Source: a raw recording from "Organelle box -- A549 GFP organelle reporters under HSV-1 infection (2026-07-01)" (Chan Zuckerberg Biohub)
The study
Live A549 human lung adenocarcinoma cells, each well carrying one GFP-tagged organelle marker, are left uninfected or infected with mCherry-tagged herpes simplex virus 1 (HSV-1) at MOI 3 and imaged on a spinning-disk confocal.

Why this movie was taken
It is one of 16 infected fields (well B3) for this marker; 9 uninfected fields come from well A3. Nobody chose it for what it shows. Top left: GFP-tagged SLC3A2, marking plasma membrane, a maximum projection that may not span the cells' whole depth. Top right: label-free phase reconstructed from brightfield, one plane. Bottom left: the virus's mCherry, which fills infected cells, one plane. Bottom right: Hoechst (DNA), one plane. Seven frames, at 0, 3, 6, 9, 12, 15 and 18 h after virus was added; 0.351 µm per pixel. Cells can move, divide or detach unseen between frames. Contrast is fixed, with gamma 0.7 for fluorescence, and the brightest parts can saturate. Bleaching, drift and focus are uncorrected. Fields of one well may overlap and are not independent replicates.

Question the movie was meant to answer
What, if anything, changes in the plasma membrane marker, cell shape, nuclei and viral mCherry signal over 18 h after virus is added, and how does this compare with uninfected fields?

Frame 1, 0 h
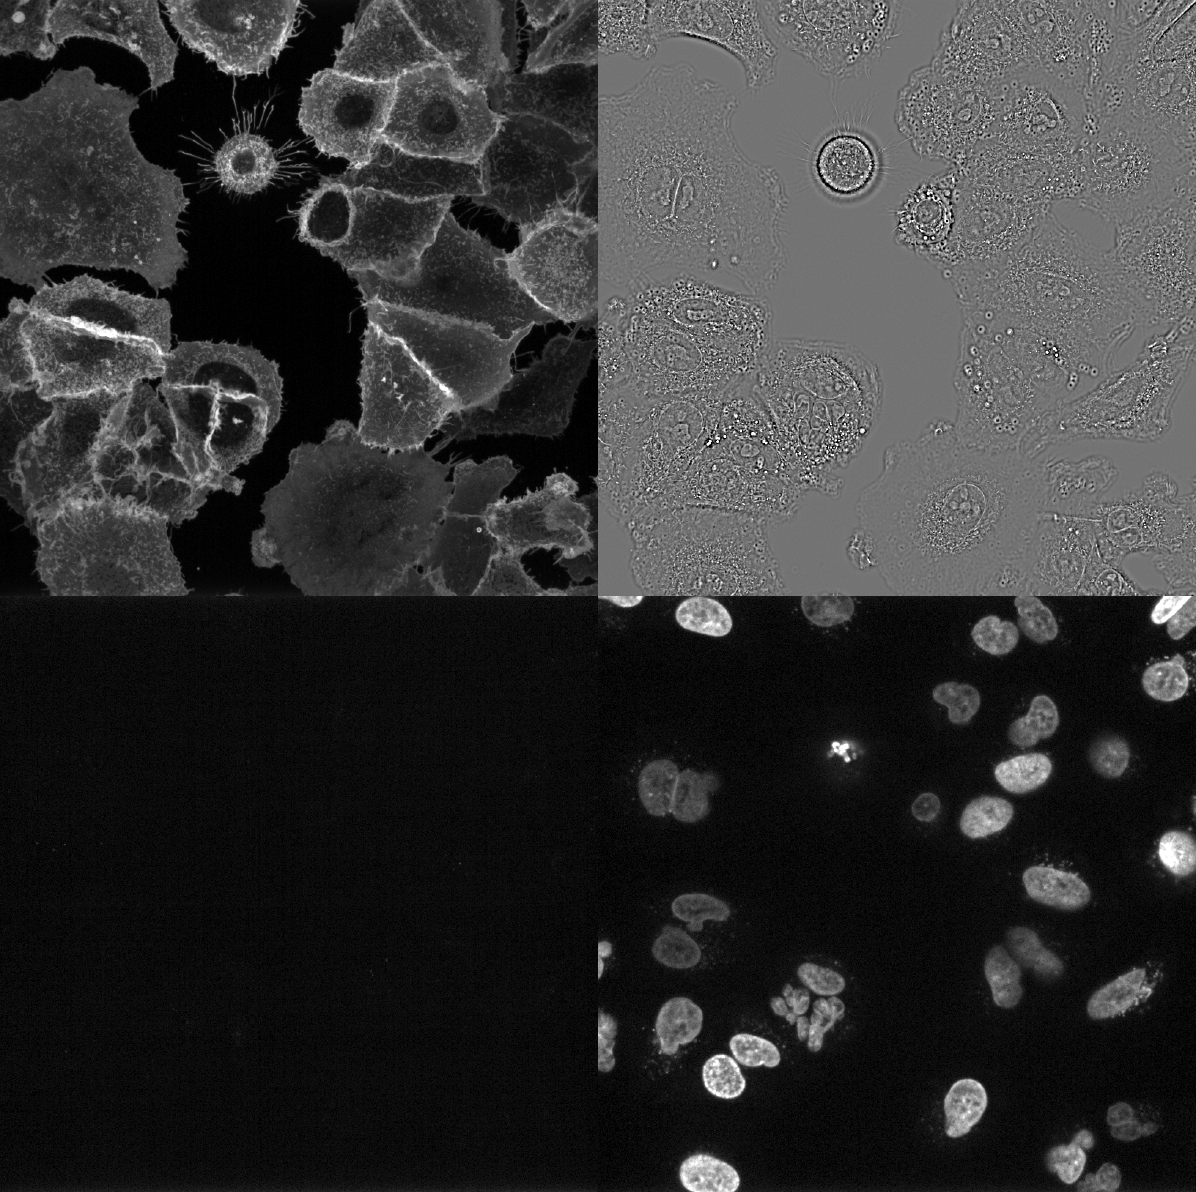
These A549 lung carcinoma cells carry GFP on SLC3A2 (CD98 heavy chain), a surface glycoprotein that, in other work, escorts amino-acid transporters such as LAT1 to the plasma membrane and associates with β1 integrins. SLC3A2 outlines flat, spread cells with fine marginal protrusions, and it is strongest where neighbours abut, probably because two membranes stand side by side and upright there. Its level also varies between cells.

HSV-1 is known to fuse with the cell membrane or an endosomal membrane, send its capsid to the nucleus, and transcribe and replicate its DNA there. The experiment asks how that programme alters the surface, adhesion and nuclei. At MOI 3, about 95% of cells should receive virus if infectious particles distribute randomly.

At 0 h no cell shows mCherry above background, as expected before viral gene expression, so this is effectively a baseline. The population is already irregular: some very large cells have thin lamellae, one has two apposed nuclei, and several nuclei are lobed or fragmented, so later nuclear oddities cannot automatically be blamed on virus. One isolated cell has rounded up, anchored by radiating SLC3A2-positive retraction fibres, with compact, clumped DNA; it is either in mitosis, perhaps abnormal, or dying, and this frame alone cannot decide.

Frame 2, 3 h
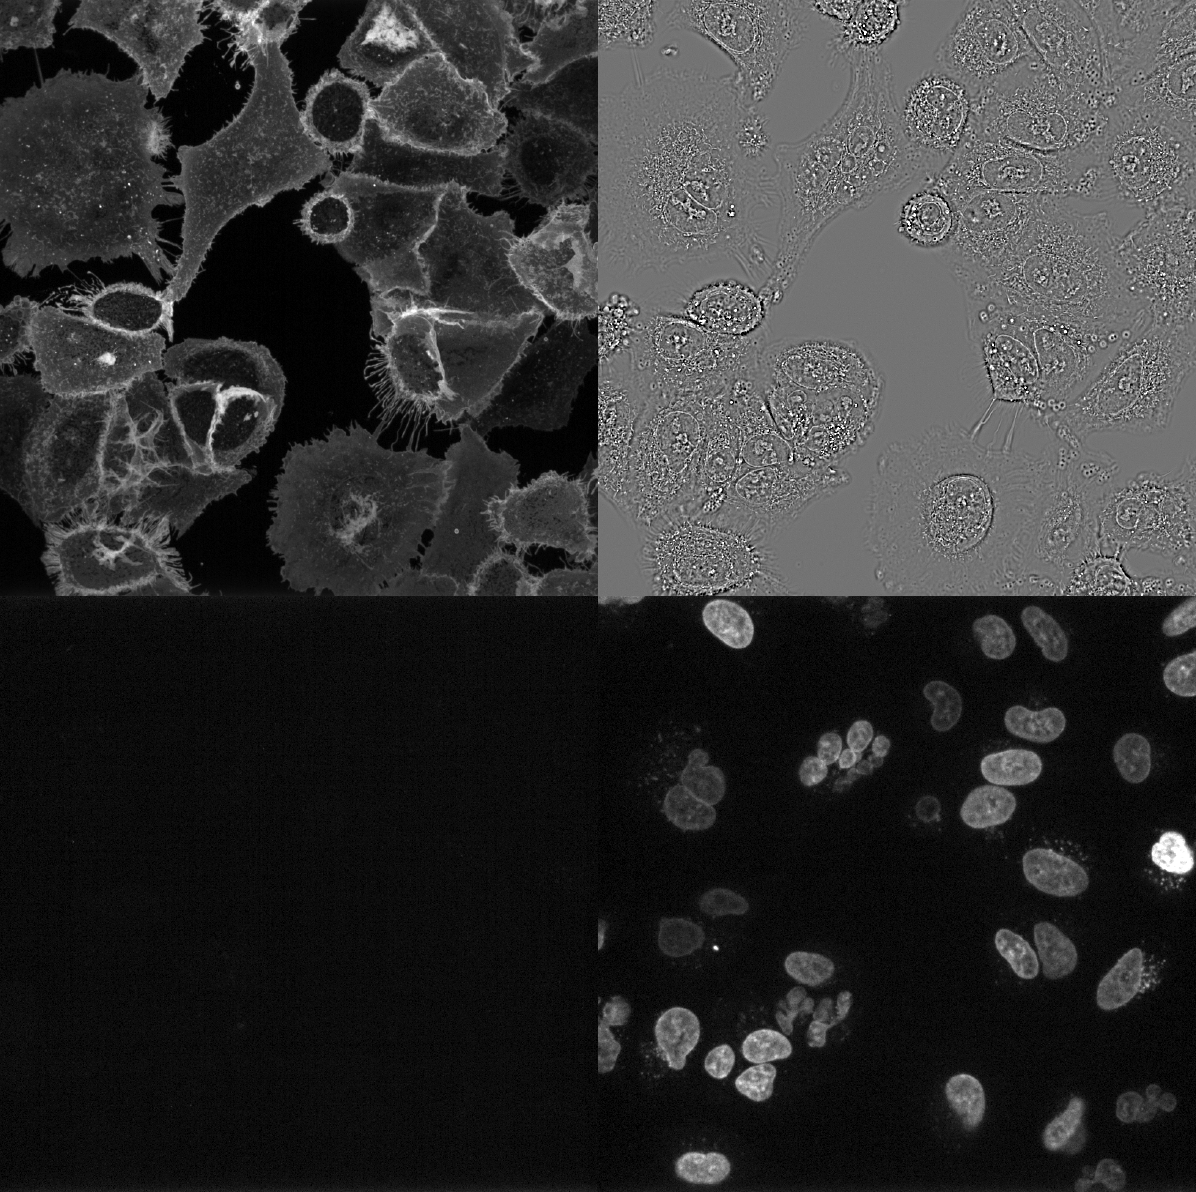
The isolated rounded cell has probably left mitosis without completing a normal division. An SLC3A2-outlined, spread cell now occupies its place and holds a cluster of small, separate nuclei instead of clumped chromatin. That favours abnormal mitosis over death, probably slippage or failed cytokinesis, although the 3 h gap hides the steps. The DNA had already clumped at 0 h, so virus need not have caused it.

Elsewhere, several neighbours have contracted or rounded, some trailing SLC3A2-positive retraction fibres, while their nuclei remain in interphase. They are therefore losing spread area without entering mitosis. In the lower-left pair, the bright contact has weakened as one partner rounded. SLC3A2 has also gathered in patches or folds over some cell centres, perhaps as slack membrane piles up.

mCherry is still absent, so infection is unconfirmed in any cell. Cells in three uninfected fields gained ground over these 3 h (cover 82–90% to 83–95%), while cover here stayed near 80%. That makes ordinary motility a poor explanation, but an early viral effect and the addition of inoculum remain indistinguishable. Nuclei also look smoother, and their Hoechst signal fell by about a quarter here against 6% or less in the uninfected fields, so bleaching alone does not explain it, though focus could contribute.

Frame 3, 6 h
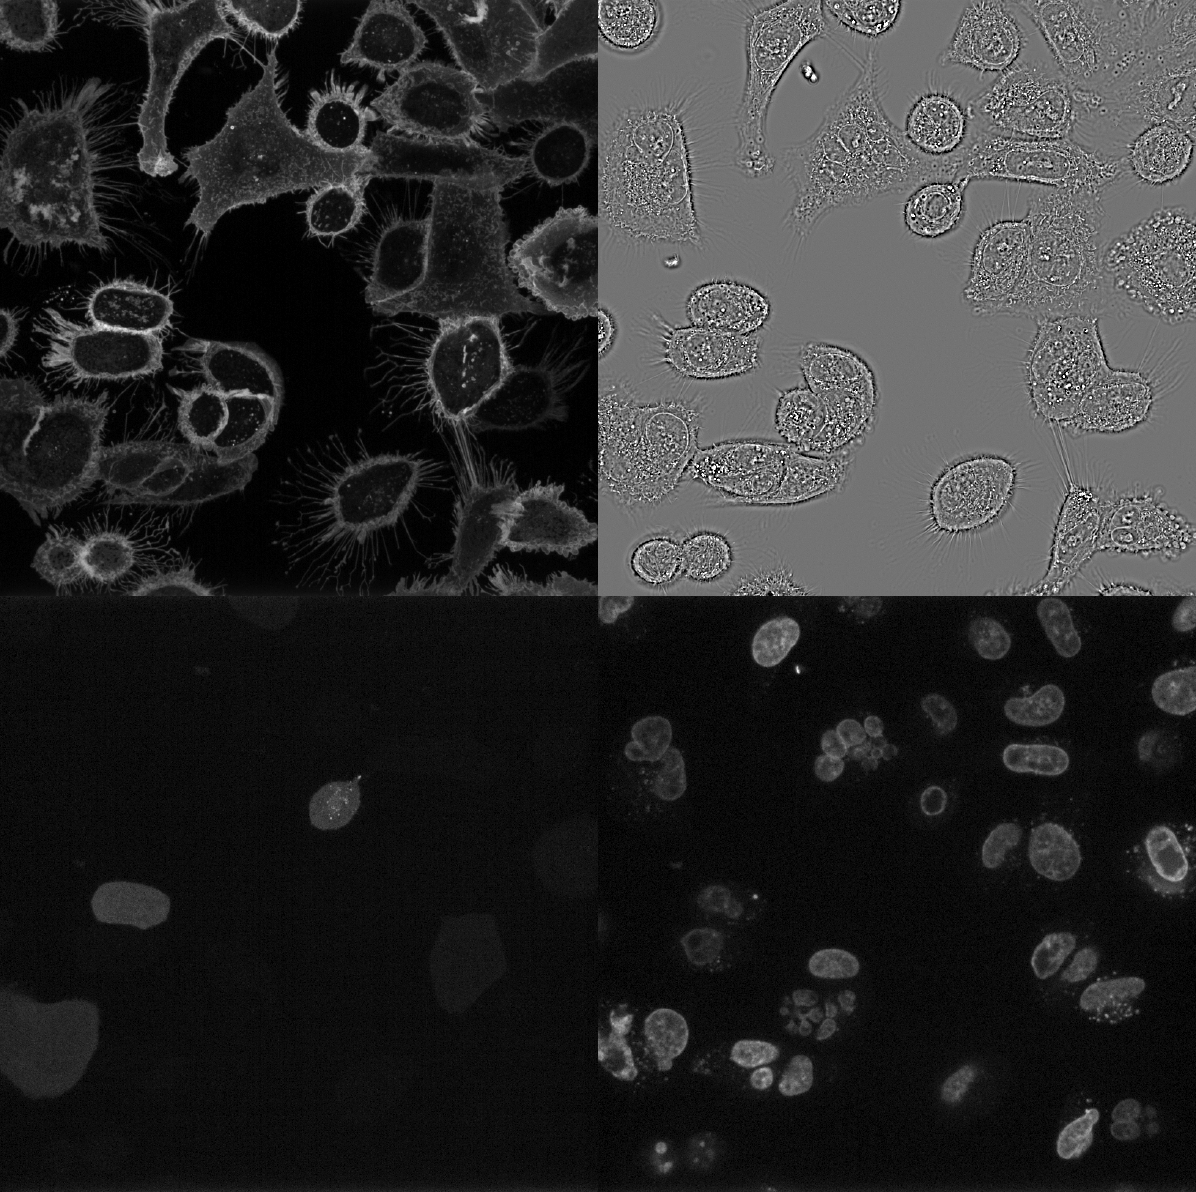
Viral gene expression has become detectable, but at different times in different cells. Diffuse mCherry fills a few cells clearly and others faintly, while most remain at or near background. At MOI 3 these negatives probably include infected cells whose reporter lags; in other work, HSV-1 expression began more than 3 h apart between cells (PMC5671993).

Contraction is now widespread, with cell cover down from 80% to 67% while three uninfected fields kept filling in. The broad, flat lower-centre cell has shrunk to an oval inside a halo of long SLC3A2-positive retraction fibres, so its body withdrew while old adhesions stayed anchored. It shows no clear mCherry, whereas the lower-left positive cell is still spread, so rounding and reporter level are only loosely linked. Dark centres in rounded cells need not mean lost SLC3A2, since the projection may miss their tops.

Just above that cell, two neighbours have probably fused. At 3 h each had one nucleus and a bright SLC3A2 contact divided them; now one oval outline holds two nuclei in even, faint mCherry, and only a beaded SLC3A2 line remains between them. Tight overlap is the alternative. In the left-hand pair, the upper cell has gathered SLC3A2 into patches.

In a few nuclei, including those of a rounded cell and a right-edge cell that both express mCherry, DNA now lines the rim around a darker interior. This fits chromatin margination by growing HSV-1 replication compartments, seen after about 4 h in Vero cells (PMC6832731), but rim-bright nuclei are not yet commoner than in uninfected fields.

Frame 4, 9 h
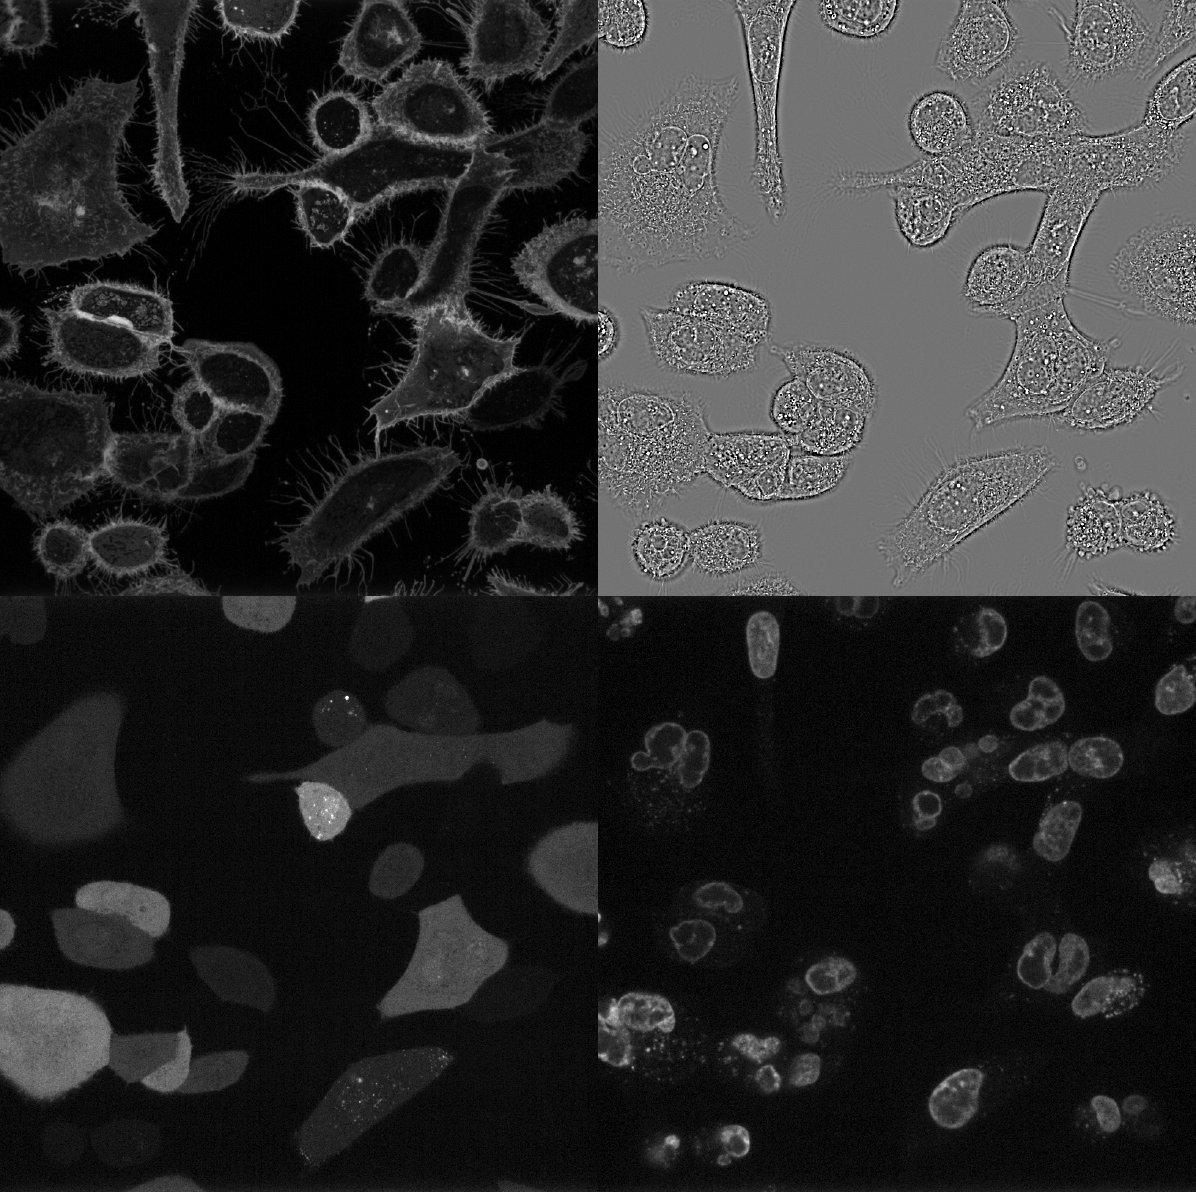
Viral gene expression has spread from a few cells to most of the field: about four in five measurable nuclei are now above mCherry background, against one in five at 6 h. Many of the 6 h negatives were therefore probably infected cells whose reporter lagged. mCherry still differs several-fold between touching neighbours, and at least one spread cell remains at background.

Fusion has probably built a larger cell above the centre. At 6 h the cell with the small-nuclei cluster was at mCherry background and its elongated neighbour was faintly positive; now one long SLC3A2 outline holds those small nuclei and two larger ones in even mCherry, as expected if cytoplasms had mixed. Overlap or unseen movement cannot be excluded.

Contraction was partly reversible. The lower-centre cell that had withdrawn inside a halo of retraction fibres has re-spread into a long, flat spindle and now contains faint mCherry with puncta. The two-nucleus oval cell above it has flattened into an mCherry-positive polygon, and the left-hand pair has built a bright SLC3A2-lined contact. These cells can still rebuild adhesions while expressing viral genes, so the early rounding was not a committed cytopathic effect. Other small cells stay rounded, including the brightest.

More nuclei now confine DNA to the rim or thin septa around dark interiors, clearly in the large multinucleate cell at left and the pair below it. About half are rim-bright, against 16–39% in three uninfected fields. With mCherry in these cells, expanding replication compartments become more likely, though Hoechst cannot show viral compartments directly.

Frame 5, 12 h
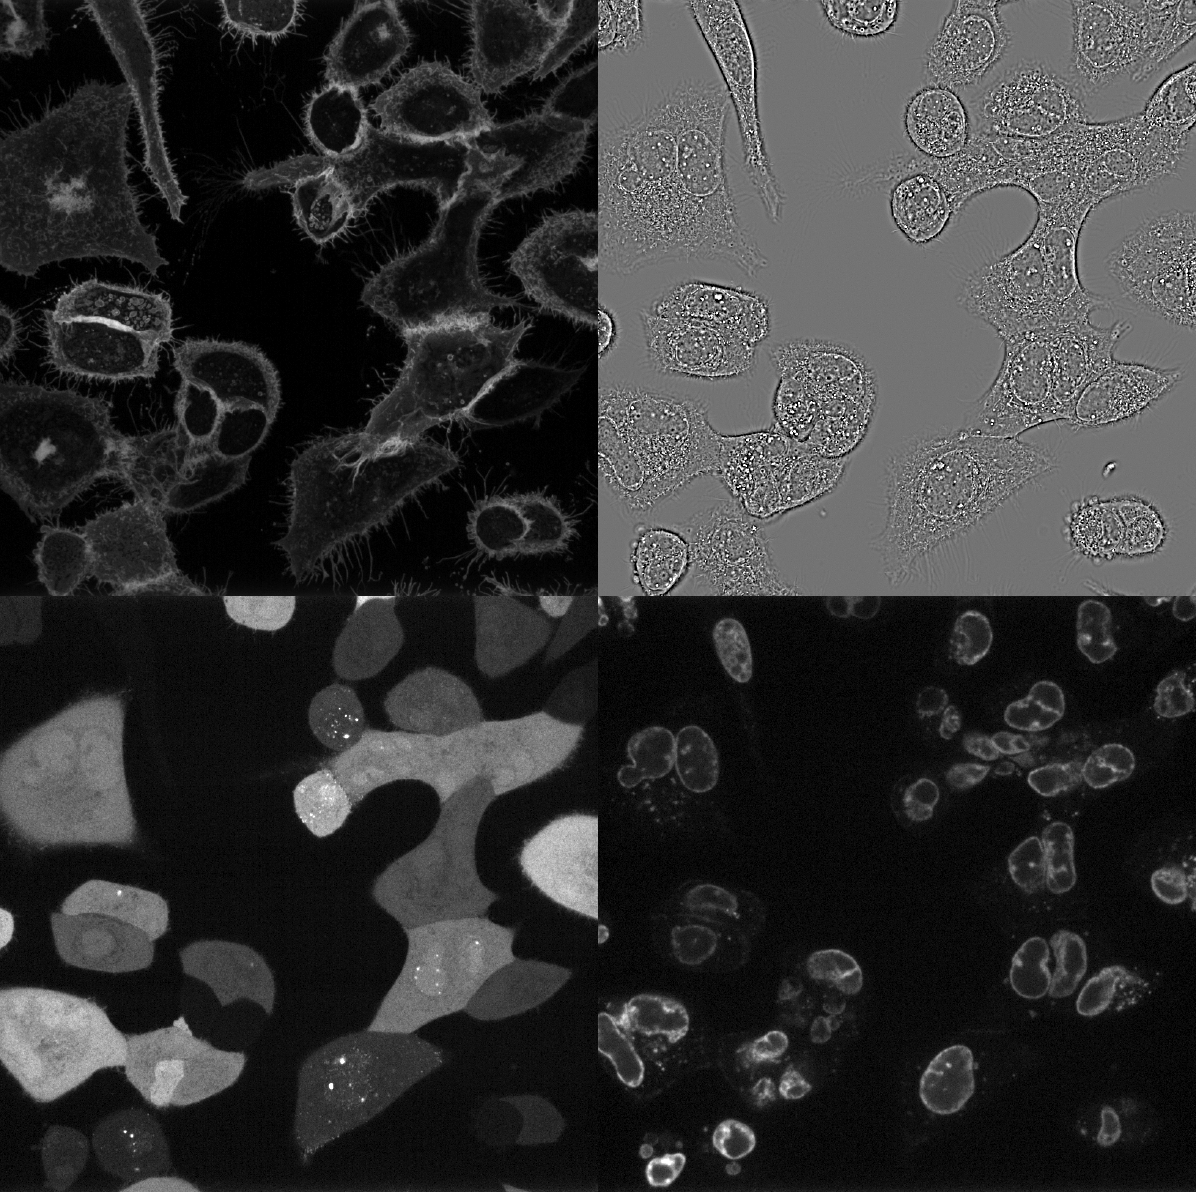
Viral gene expression keeps rising, and cell fusion is probably spreading. Beside the long central cell at 9 h, a small rounded mCherry-positive cell touched an elongated mCherry-negative one. One SLC3A2 outline now encloses two adjacent nuclei and even mCherry, as expected if their cytoplasms had mixed. A twofold mCherry step and a bright SLC3A2-lined contact still separate it from the polygonal cell below. Two cells in the lower-left cluster look similarly bright, but an SLC3A2 mesh lies between them, so overlap explains that as well. HSV-1 glycoproteins at the surface can drive fusion in other work.

mCherry is now visibly stronger in several nuclei than in their cytoplasm, with bright nuclear puncta in the polygonal cell. Nuclei in the large left cell have swollen, their section growing by about 40% in 3 h around smooth dark interiors. The upper spindle, only barely above mCherry background, keeps a textured nucleus in which small round DNA-poor pockets have appeared. That contrast strengthens the link between DNA margination and the progress of infection.

SLC3A2 has gathered beside the nuclei in the large lower-left cell. In the large left cell above it, patches present since 6 h have drawn together beside the nuclei. Golgi or recycling endosomes could hold it, although folds remain possible. Spreading continues: the lower-centre spindle has broadened and met its neighbour.

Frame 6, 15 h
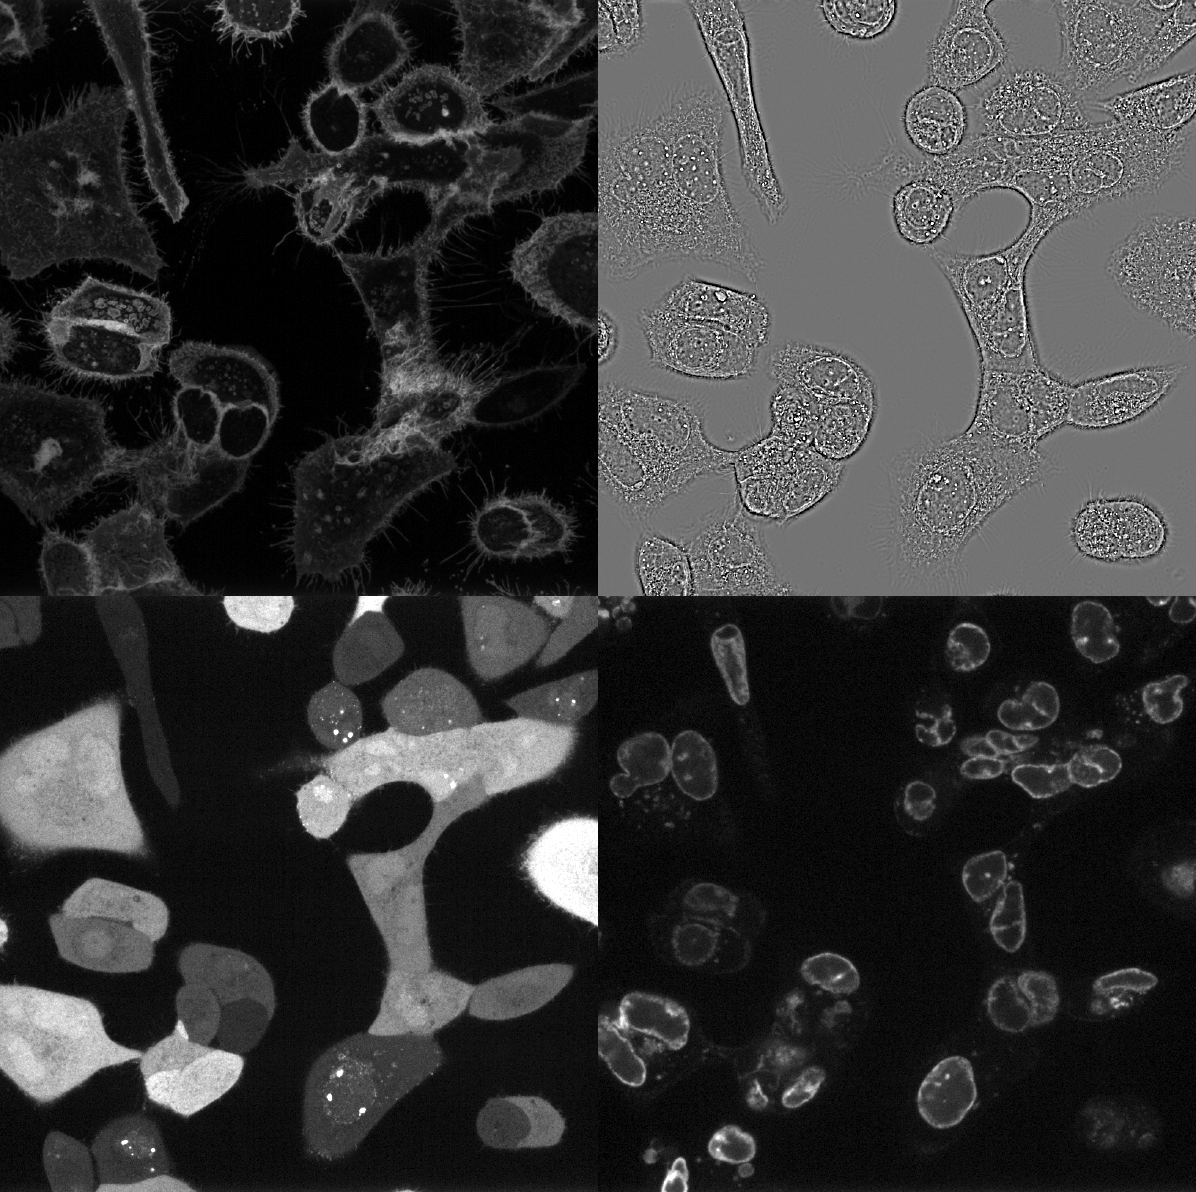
Viral expression is becoming clear in the laggards, and cytoplasmic continuity now looks likelier at one contact. The upper spindle has become clearly mCherry-positive as the small pockets in its nucleus have given way to one long DNA-poor interior with DNA at the rim. This links chromatin margination to viral expression within one cell. The two dark cells nestled in the lower-left cluster have also brightened clearly.

In the central column, the dimmer cell and the polygonal cell below it now share nearly equal mCherry, and their bright SLC3A2-lined contact has given way to a fibrous tangle. Cytoplasmic mixing would explain this, though independent expression could too. A sharp mCherry step still separates two touching cells in the lower-left cluster, and another separates the column from the oval cell beside it, so contact alone does not bring mixing.

The column has narrowed, leaving SLC3A2-positive fibres where its margin withdrew. Round SLC3A2 spots have become prominent in the lower-centre cell and an upper cell. Similar patches, present in the upper cell of the left-hand pair since 6 h, have enlarged into angular, ring-edged compartments. They may be endosomes or vacuoles, though membrane patches on the upper or lower surface remain possible.

